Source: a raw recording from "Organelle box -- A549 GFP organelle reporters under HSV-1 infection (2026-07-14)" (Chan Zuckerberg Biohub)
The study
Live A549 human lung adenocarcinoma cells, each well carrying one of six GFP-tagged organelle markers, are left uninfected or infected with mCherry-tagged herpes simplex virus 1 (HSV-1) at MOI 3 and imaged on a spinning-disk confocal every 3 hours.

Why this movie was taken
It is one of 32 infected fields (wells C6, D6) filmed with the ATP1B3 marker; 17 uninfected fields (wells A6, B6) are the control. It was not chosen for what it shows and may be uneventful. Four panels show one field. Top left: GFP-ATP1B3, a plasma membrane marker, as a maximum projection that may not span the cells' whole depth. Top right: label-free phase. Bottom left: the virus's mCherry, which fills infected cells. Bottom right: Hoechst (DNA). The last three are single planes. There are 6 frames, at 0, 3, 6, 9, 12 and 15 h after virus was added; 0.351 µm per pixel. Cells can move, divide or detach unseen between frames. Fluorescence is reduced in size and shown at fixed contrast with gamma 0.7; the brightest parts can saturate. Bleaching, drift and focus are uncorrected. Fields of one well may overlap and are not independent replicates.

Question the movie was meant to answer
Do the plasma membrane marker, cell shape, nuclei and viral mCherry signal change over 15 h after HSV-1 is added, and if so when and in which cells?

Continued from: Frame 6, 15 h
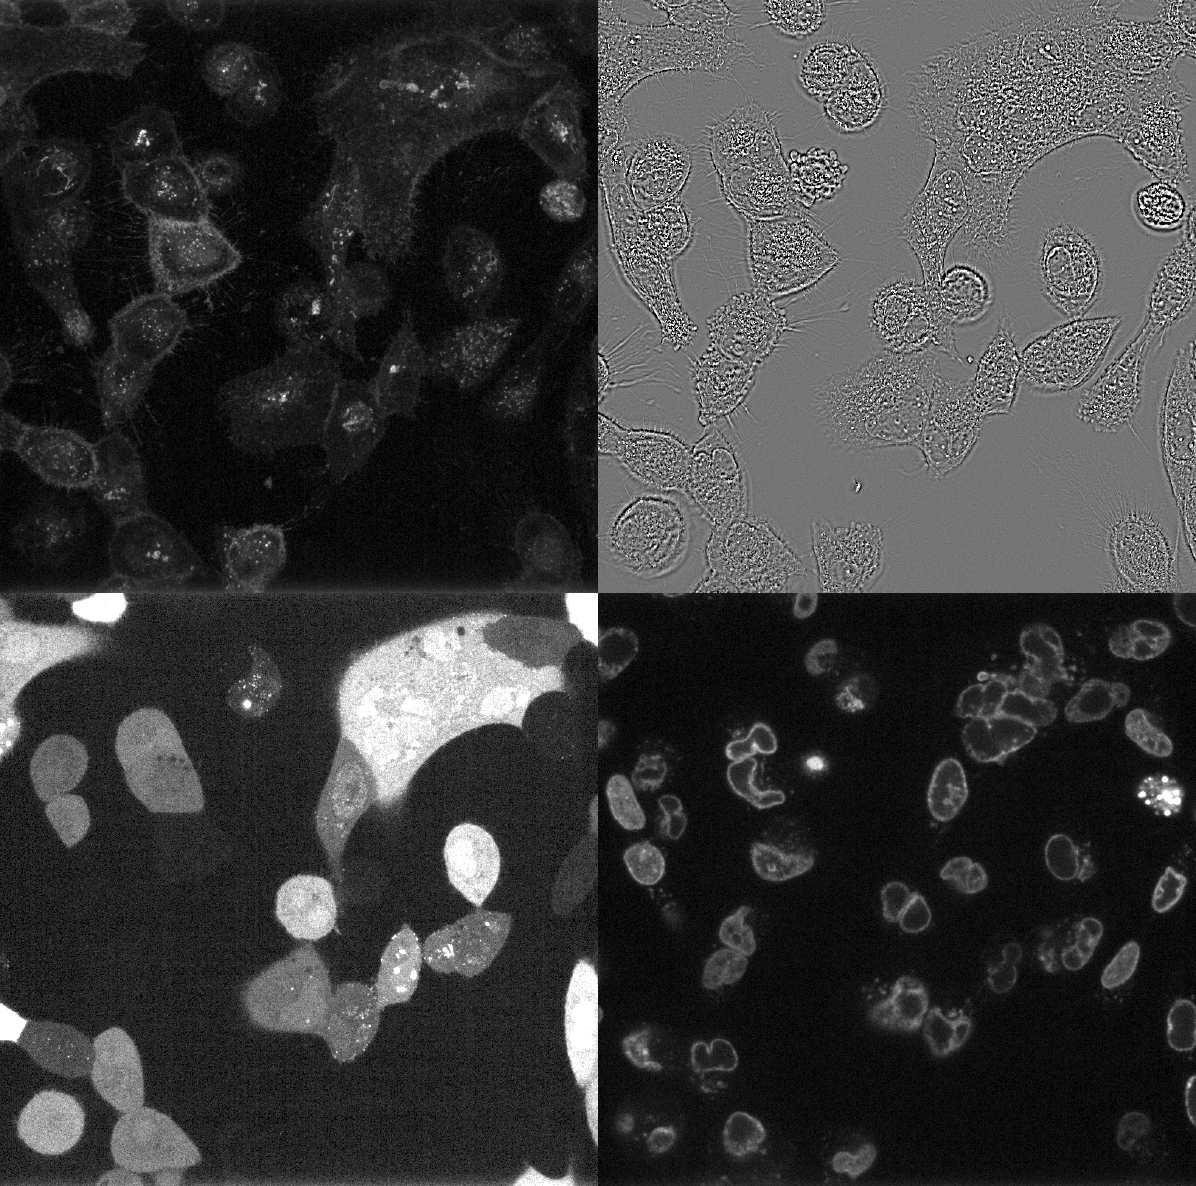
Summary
HSV-1 delivers its genome to the nucleus, takes over gene expression there, and sends its glycoproteins through the secretory and endocytic routes that ATP1B3 also uses. At 0–3 h the A549 sheet stayed spread and motile; at 3 h one narrow cell at the gap edge was just detectably mCherry-positive. By 6 h that cell was strongly positive and many cells, mostly still negative, had retracted, leaving fibres. More than a dozen cells or groups were positive by 9 h and most cells by 15 h, with onset staggered over hours. Many positive cells rounded up, and their nuclei changed from textured to dark-centred with DNA rims, probably as replication compartments displaced chromatin. A spread body shared mCherry from 9 h, with about four nuclei and later five or six, and brightened as one, probably a syncytium. ATP1B3 faded across the field to about a fifth of its 0 h level and gathered into internal clusters by 12–15 h. Of the cells already granular at 0 h, two stayed mCherry-negative, one with condensed DNA throughout and one whose DNA fragmented by 9 h; another turned positive at 15 h.

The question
This movie, with two uninfected fields and two other infected ones, largely answers yes. Viral mCherry rises from 3–6 h to 15 h, cell by cell. Cell shape changes by 6 h, before most cells are visibly positive; uninfected sheets instead closed their gaps. Dark-centred nuclei rose from 1 of 35 at 0 h to about a third at 6 h and 22 of 27 at 15 h, against fewer than a fifth at any time in uninfected fields. They were commonest in positive cells from 9 h, but many appeared before visible mCherry. ATP1B3 over the cells fell about 27% by 3 h, half by 6 h and 80% by 15 h; uninfected fields lost only 20–28% by 15 h, so bleaching does not explain it. Countable nuclei also fell here, from 35 to 27, while uninfected fields gained nuclei and showed dividing cells. These differences follow the infected wells rather than mCherry in each cell, so early infection below detection is likely but not proven, and few wells were compared.

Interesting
ATP1B3 loss, retraction and nuclear change all precede visible mCherry in many cells. Host shutoff, which degrades cellular mRNA within hours of entry in fibroblasts [PMC7925104], may remove the marker before the reporter shows. Confidence is high for the order and low for the cause. A vhs-null virus, UV-inactivated virus and an immediate-early reporter would separate incoming-virion effects from new expression.

Cells may also fuse in pairs. A rounded body split by a sharp mCherry border at 12 h is uniform at 15 h, whereas another bright and dim pair still has a clear step and so gives no support. Confidence is moderate for the syncytium and low for the pair, where overlap or delayed expression could suffice. Mixing differently labelled cells, or blocking gB or gH, with faster imaging would test this.

ATP1B3 forms enlarged bodies inside the syncytium at 12–15 h. The pump subunit may be trapped in remodelled endosomes or Golgi, though the brightest, tailed body at 12 h also carries DNA and is probably debris. Confidence is moderate that they exist and low on identity; co-staining for EEA1, LAMP1, GM130 and surface ATP1B3 would help.

